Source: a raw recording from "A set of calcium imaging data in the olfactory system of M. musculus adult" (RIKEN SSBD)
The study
Two-photon GCaMP imaging in living adult mice of olfactory sensory neurons (OSNs) and mitral/tufted cell dendrites, under controlled nasal airflow and odor presentation. Series vary airflow rate, odor, dilution, and periodic versus continuous airflow.

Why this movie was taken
It is one trial from a series on mechanosensory (airflow) responses, filmed at OSN cell bodies in the olfactory epithelium. GCaMP (variant not recorded) brightens when calcium rises. Artificial sniffing runs at one cycle per 0.6 s (inferred). The site and an odor stimulus of unknown identity are inferred from the folder name 'OE_odor'; stimulus times are not recorded, and odor onset at about 49 s is inferred from other trials' signals. Both panels show the same 509 x 24 µm strip, 0.66 µm per pixel, enlarged 3x. Top: fluorescence (gray, fixed contrast, gamma 0.8, lightly smoothed). Bottom: dF/F against the 42-47 s mean, 3 µm blur, offset not subtracted; black no change, red +18%, yellow +48%, white +90% or more (clipped), blue -15%, cyan -30%. There are 282 frames, 0.106 s apart, each the mean of 3 scans, covering 30.0-59.8 s of a 60 s recording. No motion or bleaching correction; airflow may move the tissue.

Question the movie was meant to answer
Does calcium in OSN cell bodies change during artificial sniffing and the probable odor period, and if so when and in which cells?

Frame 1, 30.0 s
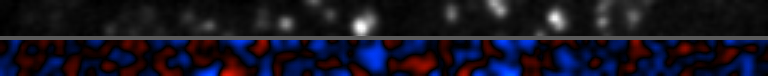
The olfactory epithelium here is a sheet of olfactory sensory neurons, each sending a dendrite with cilia into the nasal mucus and an axon to the bulb. From other work, each mature neuron expresses essentially one odorant receptor. Odor binding activates Golf and adenylyl cyclase 3; cAMP opens CNG channels, calcium enters the cilia, and calcium-gated chloride efflux adds depolarization. Spikes then open voltage-gated calcium channels, which is probably much of what somatic GCaMP reports. Some of these neurons also respond to airflow pressure, apparently through the same cAMP cascade, so the experiment asks whether sniffing alone drives cells and which ones a later odor recruits.

Artificial sniffing is presumably already running, with odor not expected until about 49 s. A handful of somata stand out against many dim ones, but resting brightness mixes GCaMP expression, focus and calcium, so bright does not mean active. Most of the strip shows only weak, mottled departures from the later baseline, with no group of cells clearly activated. The dimmer neighbour touching the brightest soma sits roughly 15% below that baseline, while the brightest soma itself does not. This could mean slightly lower calcium in the neighbour or a small shift of the tissue by airflow, and one frame cannot separate them.

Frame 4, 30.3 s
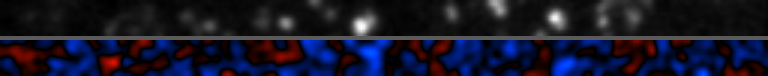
The sensory neurons show no clear calcium response over these 0.3 s, about half a presumed sniff cycle. The same somata keep nearly the same brightness, and the weak departures over the dim epithelium rearrange from one frame to the next. A real somatic transient should stay on one cell and, because calcium clearance and GCaMP unbinding are slow, usually fade over several hundred milliseconds or longer, so this flicker is mostly photon noise.

What persists is the deficit in the brightest soma's dimmer neighbour and along the flank they share. The other very bright soma has a similar deficit on the same flank, at times with a weak gain on its opposite edge. Paired gain and loss across two separate cells suggests that the epithelium sits slightly displaced from its later position, which makes movement likelier than lower calcium. Half a cycle is too short to rule out weak sniff-locked activity.

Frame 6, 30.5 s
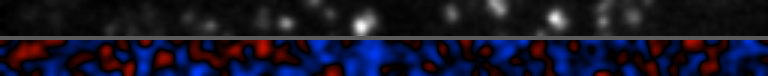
The sensory neurons still show no convincing calcium response, although the movie has now covered most of one presumed sniff cycle. The brightest somata hold their fluorescence to within about 10%, and small gains next to two dimmer somata at 30.4 s do not stay on those cells at 30.5 s. Calcium bound to GCaMP would normally outlast a single 0.1 s frame, so these are best read as noise.

The main change is a brief dimming shared by separate neurons. At 30.4 s the brightest soma, its neighbour, the paired somata at the strip's border and a soma beyond the second bright one all lose roughly 10 to 15% relative to a moment before, and by 30.5 s they have partly recovered. The flank deficit of the brightest soma is then about half as deep, while that of the second bright soma has only eased. Neurons that probably express different receptors would hardly lose and regain calcium together in 0.1 s, so a slight movement of the epithelium, perhaps by the airflow, is the likelier cause. Whether it follows the sniff rhythm needs several cycles to judge.

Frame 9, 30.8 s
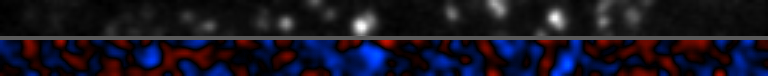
The sensory neurons brighten briefly together rather than one at a time, which speaks against a calcium transient in any of them. The most noticeable gain, roughly 20%, sits over one dimmer neuron beyond the second very bright soma at 30.6 and 30.7 s and has gone by 30.8 s. A few spikes opening voltage-gated calcium channels could brighten a soma, but the loss is too quick for typical GCaMP decay. At 30.6 s the second bright soma, a soma at the strip's border and the brightest soma also stand above their 30.4 s level by 10% or more, so this neuron is probably just the dim cell that shows a common movement best.

The two brightest neurons show no clear response of their own. Their flank deficits are plain again by 30.7 to 30.8 s, and the second soma regains a weak gain on its opposite edge. Dimming at 30.4 s followed by brightening at 30.6 to 30.7 s in separate cells strengthens the reading that the epithelium shifts back and forth. A single swing cannot yet be tied to the sniffing.

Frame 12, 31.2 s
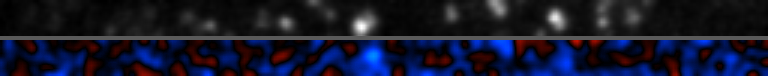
The sensory neurons still show no clear calcium response, although the record now spans about two presumed sniff cycles. The dimmer neuron that brightened at 30.6 to 30.7 s gives only a weak gain at 31.0 s, nearly gone at 31.1 s and partly back at 31.2 s, which weakens it further as a candidate for calcium signaling.

A second shared dimming dominates these frames. At 31.0 to 31.1 s both brightest somata, the paired somata at the strip's border and a soma beyond the second bright one lose about 5 to 15%, much as separate cells did at 30.4 s. The two dimmings are about 0.6 s apart, the presumed sniff period, with the shared brightening of 30.6 to 30.7 s between them. This spacing favors back-and-forth movement of the epithelium by the airflow, although two cycles are few. On top of it, the deficit in the brightest soma's dimmer neighbour persists in every frame and is strongest at 31.0 to 31.1 s. A steadier offset in position or focus could explain this lasting part, as could lower calcium in that neighbour than during the later baseline.

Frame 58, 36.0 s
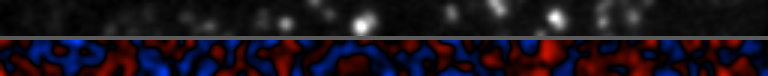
The sensory neurons still show no soma-confined calcium response after several more presumed sniffs, and what does cycle is the position of the tissue. Over these eight or so cycles the epithelium slides sideways and back by about 0.3 µm every 0.6 s, and most somata brighten and dim with it by roughly 5%, the two brightest included. For example, the deficits beside both brightest somata weaken at 35.5 s, return by 35.7 to 35.9 s and weaken again at 36.0 s, while a soma at the strip's border dims at 35.3 and 35.9 s. One dim soma tends to run in the opposite phase, as displacement or defocus allows and a common calcium signal would not. The rhythm is as regular as the presumed artificial sniff, so airflow probably moves the epithelium. Any weak sniff-locked calcium of a few percent would be hidden under this movement, and tonic airflow-evoked calcium could not be seen without a no-flow period.

The deficit beside the brightest soma is shallower than at 31.2 s, about 8% instead of 20%, while the one beside the second bright soma is nearly unchanged at about 10%. Slow drift in position or focus probably explains the first; a small calcium rise in that neighbour would look similar.

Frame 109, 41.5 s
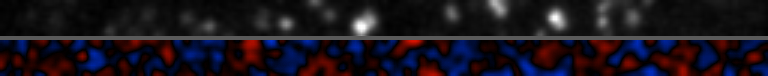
The sensory neurons remain without a detectable calcium response to the presumed sniffing. The epithelium keeps swinging by about 0.3 µm every 0.6 s, and the somata brighten and dim by roughly 5% with it. This regularity over many cycles makes sniff-driven tissue movement well supported, and it is the main fluctuation in the record so far. The lasting deficit beside the brightest soma is no longer clear at 41.5 s, which fits slow drift of the epithelium toward its baseline position or focus, though a small calcium change in the neighbour is not excluded. The flank of the second bright soma still sits near 10% below baseline.

The deepest shared dimming comes at 40.6 to 40.7 s, when the second bright soma, the paired somata at the strip's border and much of the brightest soma lose 10 to 25%, along with some dimmer neighbours, and most of it returns by 40.8 s. Separate neurons, probably expressing different receptors, would hardly clear and regain calcium together so quickly, so tissue displacement or defocus is likelier. It falls on the sniff rhythm, and a weaker, patchier dimming follows at 41.1 to 41.3 s, but its unusual depth suggests that another movement, perhaps of the animal, added to that sniff.

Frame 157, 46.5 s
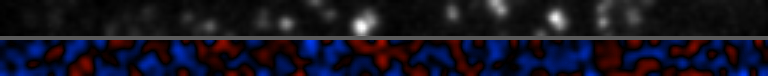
The sensory neurons remain in the same resting state just before the probable odor, but an abrupt movement interrupts this stretch. At 42.8 to 43.1 s most visible somata brighten together within one frame, by about 10% in the two brightest, 30% in other somata and up to 50% in a few dim ones. At the same moment the epithelium shifts sideways by about half a micrometre, and some dim somata lose signal instead. The gain mostly collapses by 43.2 s and is gone by about 43.5 s. So sudden and general a change, with gains and losses and with a shift of the tissue, fits a jerk of the epithelium or a change of focus far better than calcium entering all these neurons. Its cause is not recorded; a swallow, a breath or a body movement could do it.

The tissue settles slightly differently afterwards: the flank deficit of the second bright soma, near 10% until then, disappears. This moment lies inside the 42 to 47 s reference period, so near-zero change is partly built in, and the jerk raises that reference by a few percent at most in the affected cells.

The 0.6 s swing continues. The widespread weak gains at 45.7 and 46.2 s and the losses between them follow it, so they are sniff-driven movement rather than calcium cycling in many neurons. Otherwise no departure stays on one cell, which leaves a usable reference against which cell-confined, lasting odor responses should stand out.

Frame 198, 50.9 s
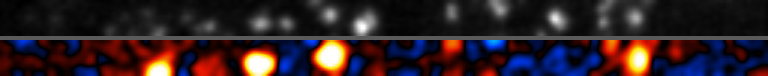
A small subset of olfactory sensory neurons now carries a strong, sustained calcium rise, the first convincing response in this record. The responder beside the brightest soma leads, leaving baseline at about 48.5 s. The other two strong responders on that side follow at 48.8 to 48.9 s, and the strong responder beyond the second bright soma and its weaker border neighbour at about 48.9 to 49.0 s. By 49.7 s four separated somata, mostly dim at 46.5 s, stand far above baseline, most of them at the display limit. Two others respond more weakly, while the two brightest somata show no comparable rise. Confinement to particular cells and persistence for over a second rule out flicker and argue strongly against tissue movement, which earlier affected most cells alike and reversed within half a second.

This pattern fits an odor binding the receptors these neurons express: cAMP signaling depolarizes them, and spikes probably admit much of the somatic calcium. The spread of onsets is within one presumed sniff cycle, so differences in receptor affinity or in odor arrival along the mucus could set the order. Odor timing is inferred, so an unrecorded airflow change remains possible.

The strong responders are still gaining fluorescence at 50.6 s, the leader most slowly, which suggests continued drive or GCaMP accumulation. The slight weakening of several cells at 50.9 s is shared with unresponsive somata and falls on the sniff-driven swing of the tissue, so it is not adaptation. A few dim somata also gain about 10%; they may be weakly driven, or collect light from active neurons out of focus.

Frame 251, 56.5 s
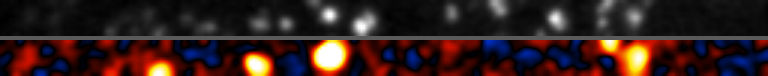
The same subset of olfactory sensory neurons stays active more than five seconds later, but their calcium levels now diverge. The responder beside the brightest soma keeps gaining until about 53 s and then holds a plateau. The next strong responder on that side peaks near 51.4 s and by 56.5 s has lost almost half of its peak. The third on that side and the responder beyond the second bright soma lose about a quarter. By contrast, the formerly weak neighbour of that last cell climbs for several seconds to a strong response by about 54 s and stays there. It lies at the strip's border, so tissue shift could contribute, but opposite changes among responders are hard to explain by one shared defocus.

Cells expressing different receptors probably differ in odor affinity and adaptation. In these neurons generally, calcium-calmodulin inhibits CNG channels [PMC7198493], which could cause the declines; continued drive or odor buildup could cause the rises. The sixth, weak responder has lost about a third of its gain; its near-vanishing at 55.6 to 55.7 s is shared with the two brightest somata and is therefore movement. The two brightest somata remain unrecruited. Without recorded odor offset, ongoing stimulation cannot be distinguished from slow calcium clearance.

A 0.6 s ripple rides on the plateau, about 4 to 8% of the brightness of most responders. It is no larger in proportion than the ripple already present before the response, or than that in unresponsive somata, so the moving tissue accounts for it and it gives no evidence of sniff-by-sniff calcium.

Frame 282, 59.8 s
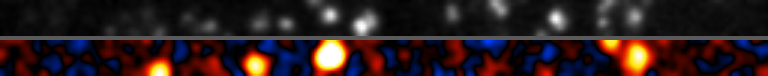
The same olfactory sensory neurons still hold elevated calcium as the recording ends, about eleven seconds after the response began, with no new strong recruits. The response is now easing in all of them, unevenly. The strong responder next along from the one beside the brightest soma has fallen furthest, to about 40% of its peak, and the third on that side to a little over half. The responder beyond the second bright soma and its border neighbour keep about 70%, the neighbour having lost some of its late gain. The responder beside the brightest soma stays at the display limit of relative change, but its fluorescence has dropped by about 15% from its plateau, so it too has begun to decline. CNG-channel desensitization or waning odor could explain the slow losses; none of these five cells returns to baseline.

The weak responder between the two brightest somata has sunk to a gain of roughly 10 to 20%. It loses even that at 59.1 s and regains it at 59.4 s. Much of the unresponsive epithelium dims and recovers with it, so tissue movement is likelier than calcium cycling.

Overall, a sparse subset responds in the probable odor period, whereas sniffing alone shows no clear response beyond moving the tissue; tonic airflow activity remains untested without a no-flow baseline.

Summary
Olfactory sensory neurons each express essentially one odorant receptor. In other work, odor-driven cAMP depolarizes them, and spikes admit calcium that somatic GCaMP probably reports; airflow can drive some through the same cascade.

From 30.0 to 48.4 s, during presumed artificial sniffing, no neuron showed a convincing calcium transient. Instead the epithelium swung sideways by about 0.3 µm every 0.6 s, and most somata brightened and dimmed by roughly 5% with it. Deficits beside the two brightest somata reflect slow drift, ending for the second in an abrupt jerk of the tissue at 42.8 to 43.1 s that briefly brightened most cells.

The response begins at about 48.5 s in the responder beside the brightest soma. The kymograph cell, two along from the brightest soma among the responders, follows at about 48.8 s and reaches the display limit within roughly half a second; the rest join by about 49.1 s. By 49.7 s four separated neurons were strongly active and two weakly, while the two brightest stayed unrecruited. The border neighbour became strong by about 54 s. The kymograph cell peaks near 51.4 s and falls to about 40% of its peak. At 59.8 s the strong responders are all easing but remain elevated.

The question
The movie answers partly. Calcium clearly rises in a sparse subset of neurons in the probable odor period, from about 48.5 s, in cell-confined, lasting responses beside unresponsive somata. The earlier period shows no clear sniff-evoked calcium response. However, the tissue itself moves at the sniff rate, so sniff-locked signals of a few percent would be hidden, and tonic airflow activity would be absorbed into the baseline because no flow-off period is shown. Odor as the cause is inferred, since stimulus identity, onset and offset are unrecorded; an airflow change near 49 s could also contribute, although the 0.6 s rhythm of the tissue continues unchanged through the onset. Sustained firing and slow calcium clearance cannot be separated.

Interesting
1. Responders diverge over time: the border neighbour rises for several seconds, the kymograph cell declines early, and the responder beside the brightest soma starts first but climbs slowest of the four strong cells and holds until about 57 s. Different receptor affinities or CNG-channel desensitization could explain this. I am fairly sure the divergence is real, though drift could affect the border cell. Repeated trials at several dilutions, with motion correction and unclipped traces, would test it.

2. The two brightest resting somata do not join, whereas several dim ones respond strongly. They may simply express other receptors, or carry high GCaMP or resting calcium that compresses dF/F. Their lack of a comparable dF/F rise is fairly certain; the reason is not. An odor panel, forskolin as a receptor-independent stimulus, and a calcium-insensitive reference dye would separate these.

3. The response outlasts many presumed sniffs without sniff-by-sniff calcium cycling that can be told from movement. A 0.6 s ripple rides on the responders, visible as late striping in the kymograph, but it is proportionally no larger than before the response or in unresponsive somata. Slow calcium or GCaMP kinetics, or odor lingering in mucus, could smooth any real cycling. Recorded airflow, motion correction with a reference dye, varied sniff rates and continuous flow would test this.

